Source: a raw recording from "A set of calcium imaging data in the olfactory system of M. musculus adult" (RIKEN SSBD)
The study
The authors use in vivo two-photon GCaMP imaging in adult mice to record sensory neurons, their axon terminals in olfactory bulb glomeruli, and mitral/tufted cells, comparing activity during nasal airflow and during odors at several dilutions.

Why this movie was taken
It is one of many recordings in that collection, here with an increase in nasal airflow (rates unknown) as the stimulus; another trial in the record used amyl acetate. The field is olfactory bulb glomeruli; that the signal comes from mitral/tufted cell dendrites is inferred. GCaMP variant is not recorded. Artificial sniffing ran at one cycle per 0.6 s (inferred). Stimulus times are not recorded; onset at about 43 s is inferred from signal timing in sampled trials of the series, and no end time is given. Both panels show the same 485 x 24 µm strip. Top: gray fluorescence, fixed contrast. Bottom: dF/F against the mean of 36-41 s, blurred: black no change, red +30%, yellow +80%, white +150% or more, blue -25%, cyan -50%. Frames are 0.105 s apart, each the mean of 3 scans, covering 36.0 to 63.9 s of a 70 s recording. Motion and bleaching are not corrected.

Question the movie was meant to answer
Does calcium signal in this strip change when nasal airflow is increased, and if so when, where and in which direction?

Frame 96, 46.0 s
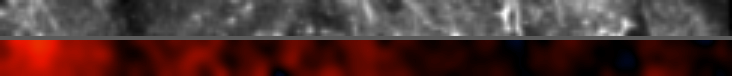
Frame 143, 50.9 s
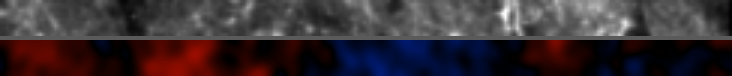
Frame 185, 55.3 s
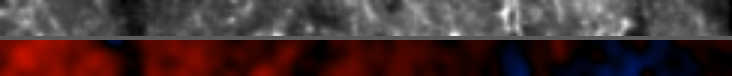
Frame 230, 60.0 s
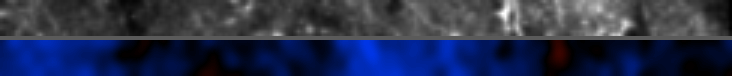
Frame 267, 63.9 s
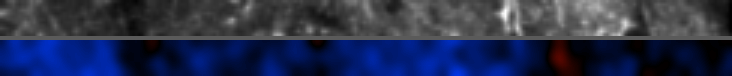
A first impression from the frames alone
The centre signals changes in flow: upward step, nearly full fade, then a downward step below baseline. Frames and kymograph show calcium jumping near 43.7 s, fading almost to baseline by about 47 s, cycling around zero until about 55.4 s, then dropping to nearly 20% below baseline and staying low for about 8 s. A return to baseline that then gives way to a large deficit suggests the stimulus was still acting in the silent period, balanced by adaptation or inhibition. Inference: this glomerulus works like a high-pass filter of flow, reporting rises and falls but not level. Stimulus times are only inferred, and bleaching or focus drift could deepen the late deficit, though neighbouring neuropil beyond the brightest processes does not step.

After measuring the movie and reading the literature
Smell-centre signal fades under airflow, then undershoots
In one recording, when air flow through a mouse's nose was raised for what appears to be about 12 seconds, calcium in one patch of the smell centre jumped, faded almost to its starting level, and then fell well below it for at least 8 seconds.

No second airflow trial, flow log or calcium-insensitive reference exists here, so everything below rests on one trial, and cause is untested.

The centre of this strip of olfactory bulb neuropil does what the first reader described. Averaged over each artificial sniff, calcium rises by 54% just after 43.7 s, fades to about 3% above its pre-stimulus level by 50-55 s, then falls from about 55.9 s to 27% below it and is still 19% low at the end. All 8 position bins across the patch fade and undershoot. The fall is over four times the largest drop in quiet stretches of the trace. Tissue shifts stay under 0.3 displayed pixels, and neuropil beyond the brightest processes is flat. Display gamma, clipping, background and normalising to that flat region do not create the pattern; three-scan averaging only trims the sniff ripple by about 5%. A slow decline of about 1% per second precedes the stimulus in both movies, so the exact baseline is soft.

The amyl acetate trial suggests when the stimulus ended: a different region there rises at 43.98 s and falls at 55.95 s. In the airflow trial, regions to the left stayed about 20% raised until that time. A stimulus still acting while the centre's mean had faded is therefore the best account (inference, about 75%).

Several results narrow the reading. Undershoot is not peculiar to the centre: all 15 left bins show it, though only 1 of them fades nearly fully. A one-time-constant high-pass filter fits badly: onset decays in about 2 s, the smaller offset deficit recovers over about 13 s. Undershoot depth tracks adaptation only weakly. The centre also fades during odor, so the fade is not specific to airflow.

Only the mean fades. In the centre the ripple at each sniff stays at 10-11% through the stimulus, but this holds in 1 of 4 responsive regions; in the other three it grows. Afterwards ripple falls below its pre-stimulus size in all four, while the odor trial changes little. Flow may thus have returned to a lower level than before; that rival, about 20%, survives.

The likely source paper was not readable, and the record has no text. Suppression of mitral/tufted glomeruli after odor ends is in print (PMC13066794); what remains is the same sign reversal after an airflow step in a patch whose mean had already faded. This is a clear single-trial case of a known kind.

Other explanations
1. After the step, flow fell below its original level, or nasal state changed (about 20%, may coexist). For: all 4 flow-responsive regions undershoot, and ripple falls in all 4 to below its pre-stimulus size (A 14.4 to 9.8%, B 12.1 to 9.0%, C 6.5 to 4.2%, D 11.6 to 6.2%; all p at most 0.002, permutation of 2-sniff fits), against about 10% or less change in the odor trial. Against: D partly recovers (1.9±0.4%/s) while A's slope is 0.25±0.5%/s, so one common drive would need region-specific recovery. Not decidable without a flow log.
2. Bleaching, focus drift or motion as the main cause (under 5%). Against: a fall within about 0.6 s, flat F, sub-0.3-px shifts. Slow drift does add several percent.
3. Hemodynamic shading or out-of-focus neuropil (about 5%). The dark vessel strip itself shows +32% then -18%, at about a tenth of D's absolute change; subtracting it leaves D unchanged.
4. Suppression of D by neighbouring glomeruli instead of D's own adaptation: not separable here.
5. Trace odor carried by faster air instead of mechanosensation: cannot be excluded; D also responds to amyl acetate.

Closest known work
Nearest: PMC13066794 (opened), two-photon GCaMP6f of mitral/tufted dendrites in mouse glomeruli; ON-responding glomeruli are suppressed after odor ends, and inverted OFF responses persist. Same: preparation type and sign reversal after the stimulus. Left as new: an airflow stimulus instead of odor, a mean that has already faded before it reverses, and sniff-resolved ripple; all in one trial.
PMC6397952 (opened): mitral/tufted cells encode increments or decrements of odor concentration from sniff to sniff. Differs: spikes, odor, direction-selective cells.
PMC3027679 (opened): rat mitral/tufted firing in deodorized air; mean rate lower at low flow, slow LFP amplitude not significantly changed by flow. The latter resembles D's steady ripple but is LFP. Differs: in passages read, steady rates, no step offset.
PMC4585128 (opened): habituation after 30 s odor attributed to the periphery, lasting minutes. Tests later pulses, not undershoot.
PMC8691435 (opened in part): honey bee glomeruli excited or inhibited by clean-air flux.
PMC12506969 (opened): airflow responses of bulb inhibitory neurons.
PMC7378796 (opened): sniff-locked GCaMP in bulb neurons. No flow step.

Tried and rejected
Motion and duplicate-frame artefacts rejected. Whole-field bleaching rejected as the cause of the step (F flat). Single-time-constant high-pass filter rejected for D. Undershoot depth following adaptation already reached: weak. Display gamma, black clipping, background and F normalisation tested and do not produce the pattern. A general separation of mean and ripple was tested and rejected: 1 of 4 regions. Even in D the ripple dips slightly during the stimulus (permutation p=0.048), so 'unchanged' is approximate. A phase shift (about +10 degrees during, -15 after in D) is small and sensitive to sniff-frequency error, so it was not used. Two scripts failed on coding errors and were rerun as a check.

